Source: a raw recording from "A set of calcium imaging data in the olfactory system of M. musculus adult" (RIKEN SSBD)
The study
Two-photon GCaMP imaging in living adult mice, in sensory neurons, their axon terminals in olfactory bulb glomeruli, and mitral/tufted cells. It compares activity during nasal airflow (natural breathing, artificial sniffing or continuous flow) and during odors at several dilutions.

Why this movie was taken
It is one trial of a series with guaiacol or acetophenone under periodic or continuous airflow. This one is labelled acetophenone 1:100, periodic airflow, about one artificial sniff per 0.6 s (inferred); another trial has the same label. The signal is thought to come from mitral/tufted dendrites in glomeruli (inferred); no structure is labelled. Both panels show the same 509 x 24 µm strip, 0.66 µm per displayed pixel. Top: GCaMP fluorescence, brighter when calcium rises. Bottom: dF/F against the 47-52 s mean; black no change, red +30%, yellow +80%, white +150% or more, blue -25%, cyan -50%. Frames are 0.106 s apart, each the mean of 3 scans, covering 47.0-68.8 s of a 76 s recording. Stimulus times are not recorded; onset near 54 s is inferred from other trials. There is no motion or bleaching correction.

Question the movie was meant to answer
Does calcium in different parts of the strip change with sniffing airflow and with the odor, and if so when, where and in which direction?

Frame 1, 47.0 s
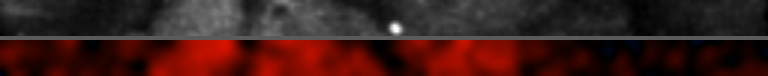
The strip probably crosses several olfactory bulb glomeruli, where sensory axons expressing the same odorant receptor converge and excite the apical tufts of mitral and tufted cells. The broad GCaMP-bright territories, about 60-90 µm across where their edges are clear, fit glomerular neuropil (median effective diameter about 78 µm in adult mice, PMC12686850), and the darker gaps are probably their borders, cell bodies or vessels. Spikes and synaptic input let calcium into the tufts, and GCaMP reports it with a short lag. From other work, olfactory sensory neurons respond to airflow as well as to odorants, in about half of glomeruli (PMC13116878), and periglomerular and short-axon cells can inhibit the tufts. Each artificial sniff may therefore drive a glomerulus before any odor arrives; the trial tests whether acetophenone adds to, reshapes or suppresses that drive.

Now, well before the inferred odor onset, three neighbouring territories hold calcium about 15-20% above their own 47-52 s mean, while tissue on either side stays within about 6% of its mean. This probably catches a peak of airflow-driven input to selected glomeruli, although one frame cannot show rhythm, and spontaneous activity or slight movement could also contribute. The compact, very bright body between two active territories stays near its mean, so its brightness reflects high resting fluorescence, perhaps a heavily labelled soma, rather than a calcium rise.

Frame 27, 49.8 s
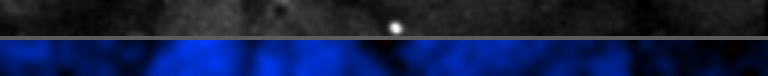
The glomerular tufts rise and fall about every 0.6 s before the inferred odor onset, as expected if each artificial sniff drives a brief burst of input. In the three active territories, troughs of roughly -10 to -20% fall near 47.4, 48.0, 48.6, 49.2 and 49.8 s, with peaks of about +5 to +25% between them. Because the reference averages over these swings, the negative values probably mark troughs between bursts and do not by themselves show inhibition.

The territories keep nearly the same rhythm but not identical bursts. At 48.4 s the first is still about 10% up when its neighbour beside the bright body has returned to its mean, so it clears this burst slightly later. The first is the strongest at 48.3 s, and the neighbour is at 48.8 s. Receptor-specific sensitivity to airflow or local inhibition could set such differences. The near end and the territory before the dark gap follow with smaller swings, so the airflow-linked group is wider than I first described, while the far end past the gap barely changes. Stable outlines and the steady bright body make movement less likely.

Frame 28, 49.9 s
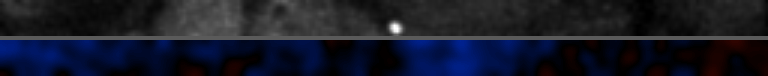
The glomerular tufts begin refilling with calcium, probably because the next artificial sniff has just driven a fresh volley of sensory input. In a single 0.1 s step the first territory climbs from about -20% to near its mean and brightens within the same outline. Its neighbour on the near side of the bright body rises from about -16% to -3%, and the territory before the dark gap also recovers. Such a shared, fast rise suggests that many afferents release glutamate almost together.

The territory beyond the bright body lags, still roughly 10% below its mean, as does tissue at the near end of the strip. The territory beyond the body also lagged in the rise at 48.7 s, so a slightly later recruitment there may recur, perhaps reflecting receptor sensitivity to airflow or early inhibition, though two examples are not proof. The far end past the dark gap shows only weak, patchy positive values, too close to noise to call a response. The steady bright body again argues against movement.

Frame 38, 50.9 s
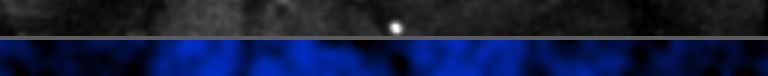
The tufts complete almost two full calcium cycles before the inferred odor onset, supporting a rhythm paced by the artificial sniffs. Calcium peaks near 50.1 s, bottoms near 50.4 s, rises again at 50.6-50.7 s and is down at 50.9 s, and this spacing continues the 0.6 s period of the earlier cycles. In the two companion acetophenone trials with continuous airflow, the same territories show no such rhythm before odor, which points to pulsed airflow rather than heartbeat or intrinsic bursting. The fall to about -15% within roughly 0.3 s suggests that each volley is brief and much of the calcium is cleared before the next.

Each cycle recruits the territories differently. The first dominates at 50.1 s, near +17%, and stays above its mean at 50.2 s when its neighbour has already returned. In the next cycle the neighbour and the near end reach about +10%, slightly above the first. Fluctuating input or local inhibition could vary the balance. The far end follows only weakly, so airflow drive appears graded across the strip.

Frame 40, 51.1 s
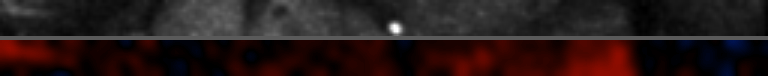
The next sniff-locked volley probably arrives now, about 0.5 s after the last calcium peak, and it recruits the territory just before the dark gap first. That territory begins to rise at 51.0 s, while the original trio is still about 11% below its mean. By 51.1 s it reaches about +13%, stopping abruptly at the gap as expected at a glomerular border. The near end rises to about +5% within that last 0.1 s, and more strongly along a thin process there, whereas the trio has only recovered to between its mean and about +7%.

The same territory was also ahead of the trio at 50.5 s, when it was already 7% up and they were still 3-5% below their means, so its lead may be a repeatable property. Its afferents may be recruited earlier in the sniff, or local inhibition may delay the others. A rise filling the territory, beside a steady bright body, is hard to explain by movement. Past the gap, tissue stays near its mean, so the airflow drive remains selective.

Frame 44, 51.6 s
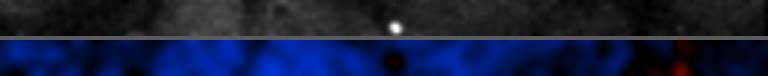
The airflow-driven calcium wave reaches neighbouring glomerular territories one after another, then clears from nearly all of them. The territory before the dark gap, which led at 51.1 s, is already fading when the one beyond the bright body peaks near +18% at 51.2 s. The first territory peaks last, near +17% at 51.3 s, and is still around its mean at 51.4 s when the others have dipped. By 51.6 s the trio is about 12-14% below its mean, and the near end and the territory before the gap about 6% below, completing a cycle at the earlier spacing.

The staggered peaks probably reflect glomerulus-specific afferent timing or local inhibition. A 0.2 s spread is too long to be a scanning delay. The first territory also outlasted its neighbour at 48.4 and 50.2 s, so late clearing recurs there. The trough fits the pause between sniffs and needs no active inhibition. Past the gap, one small positive spot in dim tissue is probably noise.

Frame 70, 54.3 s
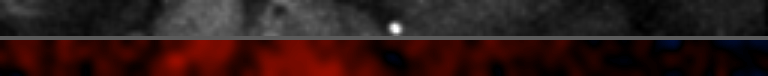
The glomerular tufts keep following the artificial sniffs and show no recognisable odor response yet, although 54.3 s lies just past the inferred onset. The first territory peaks near +26% and its neighbour near +17% at 54.2 s, close to earlier airflow peaks, and both are already falling through about +12% at 54.3 s. Acetophenone may not have arrived, or these glomeruli may respond weakly or later.

The pacing is unchanged: successive troughs of about -10 to -20% come near 52.2, 52.7, 53.3 and 53.9 s.

Different territories dominate within a cycle. At 52.9 s, early in a burst, the neighbour and the territory before the dark gap are about 11% up while the first is only just above its mean; at 52.5 s, late in a burst, the first and the near end are about 12% up while the territory before the gap has returned to its mean. This supports the order at 51.1-51.3 s, with the first territory slightly late, although cycle-to-cycle differences of 0.1 s are at the limit of the sampling. Past the gap, the drive remains weak.

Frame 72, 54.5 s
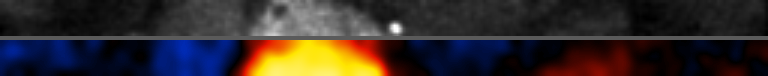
Acetophenone has probably just reached its receptors, because a single glomerular territory, the first one's neighbour beside the bright body, takes in far more calcium than any earlier airflow cycle produced. After the last sniff peak it had fallen back to around its mean at 54.4 s, then within 0.1 s its core jumps to about +80-100%, against earlier peaks of at most about 20%. The rise fills roughly 90 µm and stops at the dark borders, as expected if afferents sharing one receptor type excite the same mitral/tufted tufts together. The timing fits the inferred odor onset. The same territory also leads by about 0.1 s in the three companion acetophenone trials but not in two guaiacol trials, which makes an unusually strong spontaneous burst unlikely.

The first territory is about 12% below its mean, no deeper than its usual trough, so lateral inhibition is possible but not shown. The territory before the dark gap is rising to about +9%, which matches its usual early place in the airflow cycle. The steady bright body argues against movement.

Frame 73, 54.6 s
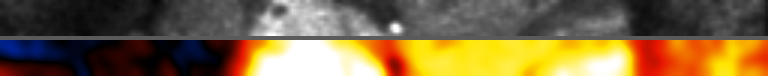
Acetophenone input now recruits glomerular territories well beyond the first responder, so the burst at 54.5 s was the leading edge of a broad odor response rather than an isolated spontaneous event. The neighbour beside the bright body climbs from about +80-100% to at least +150% in its core. The territory beyond the body jumps from about 4% below its mean to roughly +90% in 0.1 s, and the one before the dark gap from about +9% to more than +100%. The small early rise there at 54.5 s was within its airflow range, so whether it already carried odor is unclear.

Past the gap, tissue that barely followed airflow gains about 45-80%, so weak airflow drive did not mean it was unresponsive. The 0.1 s stagger probably reflects receptor sensitivity, since in other work glomeruli with larger responses are activated earlier after inhalation (PMC12236928).

The first territory only recovers from about -12% to near its mean, and the near end stays close to its mean. Both follow airflow, so their silence here may mean weak odor input, inhibition or a later response.

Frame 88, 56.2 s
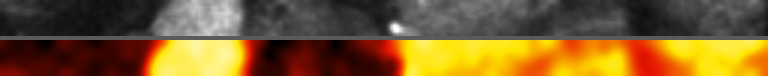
The glomeruli now diverge while acetophenone probably persists: some follow each sniff, one responds late, and the first to respond fades. The territories beyond the bright body and past the gap peak near or above +140% at 54.8, 55.4 and 56.0 s, falling only to about +50-75% at 55.1 and 55.7 s. Each odor-laden sniff therefore probably adds calcium before the last burst clears.

The first territory responds after all, jumping to about +80% by 54.8 s and peaking near +110-125% at 55.0, 55.6 and 56.2 s, each time after the others. It stays near +110% at 55.7 s while the others are in a trough, then dips to about +65% at 55.9 s as they rise. This extends the slight lateness of its airflow peak at 51.3 s.

Its neighbour still answers each sniff, and early in it, but with shrinking peaks: above +140%, then about +125% and +75%. Between sniffs it drains further each time, and by 56.2 s it is near its mean. Receptor adaptation, depolarization block of the afferents or presynaptic inhibition could explain this; bleaching is unlikely while the first territory stays bright. The near end rises only about 10%, little more than its airflow swings.

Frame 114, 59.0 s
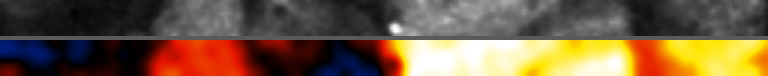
Acetophenone-driven glomeruli remain locked to the sniff, but in a fixed order. The territory beyond the bright body reaches about +140-150% at 56.6, 57.2 and 59.0 s, when the first territory is only around +35-50%. At 58.0 and 58.5 s the first is near +90% while the others are falling, at roughly +55-100%. This repeats every 0.6 s, so it reflects a stable lag of about 0.2 s in the first territory rather than competing slow responses. Before odor its mean lag was only a few hundredths of a second, so the odor has shifted its timing. Late afferent recruitment or early-phase inhibition could each cause it; in other work, mitral/tufted cells of late glomeruli are suppressed by earlier ones (PMC12236928).

The first territory's neighbour loses its odor response over several more sniffs rather than at once. Its peaks shrink from about +50% at 56.4 s through +36 and +23% to about +16% at 58.9 s, about 0.1 s ahead of the others, while its troughs sink from -7% to about -18%. Complete, sustained depolarization block now looks less likely; receptor adaptation or presynaptic inhibition fits better. The near end swings between only about +8% and -6%, roughly half its pre-odor modulation, perhaps through inhibition from its active neighbours.

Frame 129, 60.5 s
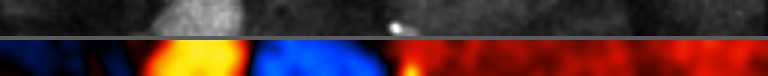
The acetophenone-driven glomeruli keep answering each sniff with only slow loss of strength, then approach a point where the next volley should begin. Beyond the bright body, peaks near 59.0, 59.6 and 60.2 s fall gently from about +140% to +130%, and past the gap peaks stay near +90%. The first territory's late peaks also shrink little, from about +95% to +85%. By 60.5 s the territories beyond the body are down to about +20%, below the previous troughs of roughly +30-40%. This is where they would normally be starting to rise, so a weaker or missing volley is possible, but sustained adaptation of these glomeruli is not shown.

The phase order is clear: at 59.7 s the neighbour has already fallen to about -11%, the territories beyond are still near +80-105%, and the first is climbing toward its late peak. The neighbour's early, brief burst fits its lead at 54.5 s, and it is now only +12 and +5% at its peaks. Its trough near -24% at 60.5 s is slightly below the pre-odor range, so mild added suppression becomes possible. A small process beside the bright body stays far above its surroundings as they fall, perhaps because it clears calcium more slowly.

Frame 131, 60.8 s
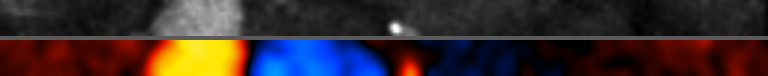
The acetophenone-driven glomeruli beyond the bright body lose the rest of their burst calcium, and the expected next odor volley does not appear by 60.8 s. Their tufts fall from about +20% to around their pre-odor mean in 0.2 s, and tissue past the gap falls from about +26% to +9%. The last peak was at 60.2 s, and the regular 0.6 s spacing put another near 60.8 s. The odor has probably stopped; adaptation alone is unlikely to abolish a volley so abruptly when the previous one still reached about +130%. The near end rises from about -2% to +10% at its usual point in the airflow cycle, so the artificial sniff itself probably arrived on time but without odor.

The first territory holds near +80% instead of dipping to about +35%, as it did when the others peaked. One possibility is that the others' activity, or early-phase input to local inhibitory cells, normally curtails it; continuing late input or slow calcium clearance could also explain this. Its neighbour stays about 25% below its mean without even the small airflow burst it had before odor, so lost drive or suppression fits. The process beside the bright body also falls, still lagging its surroundings.

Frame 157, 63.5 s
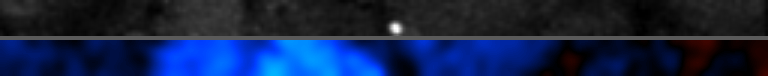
The odor response ends, but the artificial sniffs go on, and the glomeruli differ in how well they follow them. The near end rises and falls every 0.6 s throughout, peaking at about +5-10% at 61.4, 62.1, 62.7 and 63.2 s and dipping to about -5 to -8% between, on the same beat and at the same size as before odor. The first territory, last to hold its odor response, drops from about +80% to +25% by 61.2 s and -13% by 61.7 s, then stays near -20% with only faint sniff ripples of a few percent. Its neighbour lies flat at about -30%, and the territory beyond the bright body near -10 to -15%, both without clear swings.

These glomeruli swung by 20-30% per sniff before odor, so their airflow response has been largely lost while the airflow persists. Adapted afferents, presynaptic inhibition or post-odor suppression of the tufts could each do this; the reference included sniff-driven activity, so some of the deficit is simply missing bursts. The neighbour's -30% is deeper than its pre-odor troughs of about -16%, which favours additional suppression, though incomplete clearance between earlier bursts could also have raised those troughs. Past the gap, tissue hovers near its mean, as expected from its weak airflow drive.

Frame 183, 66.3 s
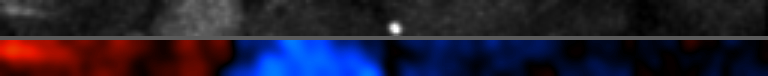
The first territory regains its airflow response, joining the near end in a regular rhythm of one burst per artificial sniff. The near end peaks at about +8-15% near 63.8, 64.5, 65.0, 65.6 and 66.3 s and dips to about -3 to -8% between, while a thin process there, perhaps a dendrite, brightens with every burst. The first territory's swings grow from a few percent to about 25-30%, from -28% to -2% around 64.4 s and from about -20% to +7% by 66.3 s, close to their pre-odor size and in step with the near end. Its late odor timing has therefore gone, so the roughly 0.2 s lag belonged to the odor response.

This recovery over a few seconds fits afferents or tufts emerging from adaptation or post-odor inhibition, and it shows that bleaching contributed little to the earlier deficit. The territory beyond the bright body regains only small swings, from about -16% to between -6 and -12%. The neighbour stays near -30% with no sniff modulation, although the airflow clearly continues beside it, so lasting loss of its drive or suppression of its tufts is more likely than absent sniffs.

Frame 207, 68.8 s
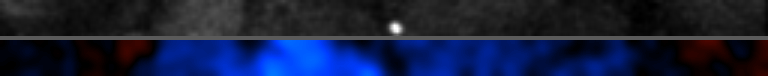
The near end and the first territory follow every artificial sniff, showing that airflow drive and tuft excitability persist after the odor response. The near end peaks at 66.8, 67.4, 68.0 and 68.6 s, and the first territory rises with it from about -20% to around its mean or slightly above. Their shared beat keeps the pre-odor period and phase, so common airflow input explains it better than spontaneous bursting or local coupling. The territory beyond the bright body follows more weakly, mostly between about -16% and -4%, less than half its pre-odor swing.

The neighbour stays near -28% with almost no sniff modulation, easing to about -23% only at 68.8 s. In companion acetophenone trials with continuous airflow, the same territory had no sniff rhythm to lose, yet it also fell about 25% below its mean after odor and was back near its mean by about 68 s. Loss of pulsed airflow drive therefore cannot be the whole cause; receptor adaptation, presynaptic inhibition or suppression of the tufts is likely, and it lasts longer here. In other work, suppressed mitral/tufted calcium was nearly always accompanied by reduced glutamate input (PMC8059884), which favours a presynaptic or afferent site. The near-steady bright body and the first territory's recoveries argue against general bleaching.

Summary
The strip probably crosses olfactory bulb glomeruli, where sensory axons drive mitral/tufted tufts and GCaMP reports the resulting calcium. From 47 to 54.4 s, several territories rise about 10-25% and fall to about -10 to -20% every 0.6 s, driven by pulsed airflow; trials with continuous airflow lack this rhythm. At 54.5 s the neighbour beside the bright body leaps to +80-100%, and by 54.6 s the territories beyond it follow; acetophenone has probably arrived. The first territory joins by 54.8 s. Most territories then pulse with every odor-laden sniff, peaking at +90-150%, with the first about 0.2 s late. The neighbour's peaks shrink sniff by sniff, from over +140% to +5% by 60.0 s. The last odor volley peaks at 60.2 s, and the one due at 60.8 s is missing, but the sniffs continue: the near end keeps its 0.6 s rhythm to the end. The first territory loses its odor calcium by 61.7 s, sits near -20% with faint ripples, then regains near-normal sniff swings from about 64.4 s. The territory beyond the bright body recovers only partly, and the neighbour stays near -30% with no sniff modulation.

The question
Largely answered. Calcium changes in both directions and differs by place. Airflow cycling before 54.4 s involves territories up to the dark gap, and only weakly the tissue past it. The odor response begins at 54.5 s, spreads at 54.6 s and includes tissue past the gap; the near end shows only about +10% and its sniff modulation halves during odor. The first territory, nearly in phase with the others under airflow, becomes late under acetophenone and returns to phase afterwards. After odor, airflow drive persists unchanged at the near end, recovers in the first territory, and is lost in the neighbour. Sniff troughs are not proof of inhibition because the reference contains sniff activity, but the neighbour's deficit also occurs under continuous airflow, where it is reversible within the trial. Stimulus times are unrecorded, so onset and offset remain inferred.

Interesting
1. Odor shifts the first territory's peak about 0.2 s later than the other territories', a lag repeated in the companion acetophenone trials and much smaller with guaiacol. Late afferent recruitment or early-phase inhibition could explain it. I am confident of the lag, not its cause. Image axon terminals and tufts together, vary concentration and block GABA receptors.

2. The neighbour responds first, then its peaks decay over about ten sniffs, and afterwards it ignores airflow that still drives the near end. Receptor adaptation, presynaptic inhibition or later suppression are possible; bleaching is not, since it recovers in continuous-flow trials. The time course is clear; the mechanism is not. Compare terminal calcium with glutamate release, block GABA-B and D2 receptors, and record a longer recovery.

3. Airflow responses return at different rates after odor (61.7-68.8 s): never lost at the near end, back within about 4 s in the first territory, partial beyond the bright body, absent in the neighbour. The size of the odor response alone does not predict this, because the first territory responded strongly. Confidence in the rhythm is high, in its cause low. Test whether airflow recovery tracks afferent adaptation by imaging axon terminals after odors of graded strength and duration.

